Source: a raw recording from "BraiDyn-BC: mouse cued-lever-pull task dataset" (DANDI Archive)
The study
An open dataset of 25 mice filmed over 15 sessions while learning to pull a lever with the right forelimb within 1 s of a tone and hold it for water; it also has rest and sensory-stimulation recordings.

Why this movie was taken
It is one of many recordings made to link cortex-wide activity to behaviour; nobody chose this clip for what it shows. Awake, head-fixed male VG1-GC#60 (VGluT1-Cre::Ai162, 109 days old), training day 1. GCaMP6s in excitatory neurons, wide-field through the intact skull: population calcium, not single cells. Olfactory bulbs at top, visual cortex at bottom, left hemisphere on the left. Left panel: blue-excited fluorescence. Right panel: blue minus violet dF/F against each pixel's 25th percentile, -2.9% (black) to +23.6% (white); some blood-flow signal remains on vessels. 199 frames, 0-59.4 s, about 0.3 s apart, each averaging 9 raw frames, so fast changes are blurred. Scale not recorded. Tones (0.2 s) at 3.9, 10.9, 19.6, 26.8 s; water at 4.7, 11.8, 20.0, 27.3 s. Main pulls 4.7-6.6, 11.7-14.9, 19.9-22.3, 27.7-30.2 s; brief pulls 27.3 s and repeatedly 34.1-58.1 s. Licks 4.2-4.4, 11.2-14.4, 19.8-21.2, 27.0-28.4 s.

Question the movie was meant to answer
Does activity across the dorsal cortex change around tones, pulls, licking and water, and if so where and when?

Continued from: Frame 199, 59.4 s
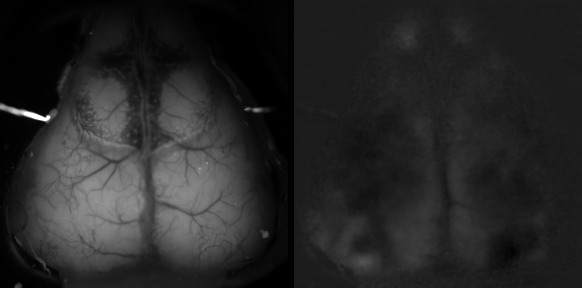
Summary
Excitatory neurons across the dorsal cortex report population calcium, blurred by GCaMP6s kinetics and residual blood-flow signal. The mouse's cortex alternates between three broad patterns. Around each tone (4.2, 11.4, 19.8, 27.6 s), frontal, body-sensory and often posterior cortex rise together as licking and pulling begin, probably through arousal and movement; the midline veins flare too, probably through altered venous filling. While the lever is held, activity concentrates in somatosensory-parietal cortex. The two sides usually rise together, stronger on the left in the first three pulls, opposite the pulling limb; the left forelimb area leads in the second and fourth. This fits limb and posture feedback. After release it halves in about 1 s, sometimes with a longer tail. Between actions, visual and posterolateral cortex fires bilateral bouts, strongest at 15.3-16.2 s and again near 18.6, 36.3, 39.0, 40.5, 46.8-48.3 and 56-57 s, probably from visual or internally generated drive. After 34.1 s, most brief pulls are followed within 0.3-0.6 s by a small rise in left forelimb, somatosensory and medial frontal cortex (about 1.5-3% on average), while posterolateral cortex falls. Anterior-lateral frontal bands also appear at 52.2 and 57.9 s without a logged tone or lick. The olfactory bulbs vary partly independently, perhaps with sniffing.

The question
Partly. Activity changes around every tone: the cortex brightens broadly within about 0.3-0.8 s (4.2, 11.4, 19.8, 27.6 s). Holding is accompanied by somatosensory-parietal activity (4.8-6.9, 12.6-15.3, 20.1-22.5, 28.2-30.3 s). Frontal activity often overlaps licking, falling near its end at 21.6 and 29.4 s, but the first pull and the 52.2 s frame show that licking is not required. Water brings no separable response because it arrives during pulling and, in three trials, licking. Smaller but similar activity with brief pulls alone, flaring veins and 0.3 s averaging mean that four trials cannot isolate sound, reward, arousal and movement, or show learning.

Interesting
1. Posterior bouts oppose body-sensory cortex (39-41, 46-50, 52, 54-57 s), with little body movement on the load sensor, and brief pulls repeatedly reverse the balance. This could mark switching between movement-related and visual or internal states. The pattern is fairly certain in this clip (correlation about -0.5 after 38 s), and a day-6 recording of this mouse has one such bout, though no general opposition. Fast recovery at pulls favours a neural part, but blood volume may deepen the dips. The large bout at 16 s differs, because body-sensory cortex was still active. Test with pupil, eye and body video, recordings in darkness, and electrophysiology.

2. Posterolateral rims outlast a darker core (36-37, 48-51, 54-57 s; a left rim remains at 59.4 s). Higher visual areas or lateral primary visual cortex may stay active after its centre falls silent, or blood volume may darken the core. A flash map from this mouse places both within visually responsive cortex but does not separate the areas. Confidence is low. Test with retinotopic mapping and a calcium-insensitive fluorophore or independent reflectance imaging.

3. During the fourth pull, a left focus, probably forelimb cortex, is joined by a right one and then by bilateral patches behind them (28.2-30.3 s). Limb feedback may give way to whole-body bracing. The order is visible, but the explanation is tentative. Test by mapping paw and trunk touch, then aligning many pulls to limb video and muscle recordings, including left-paw pulls.

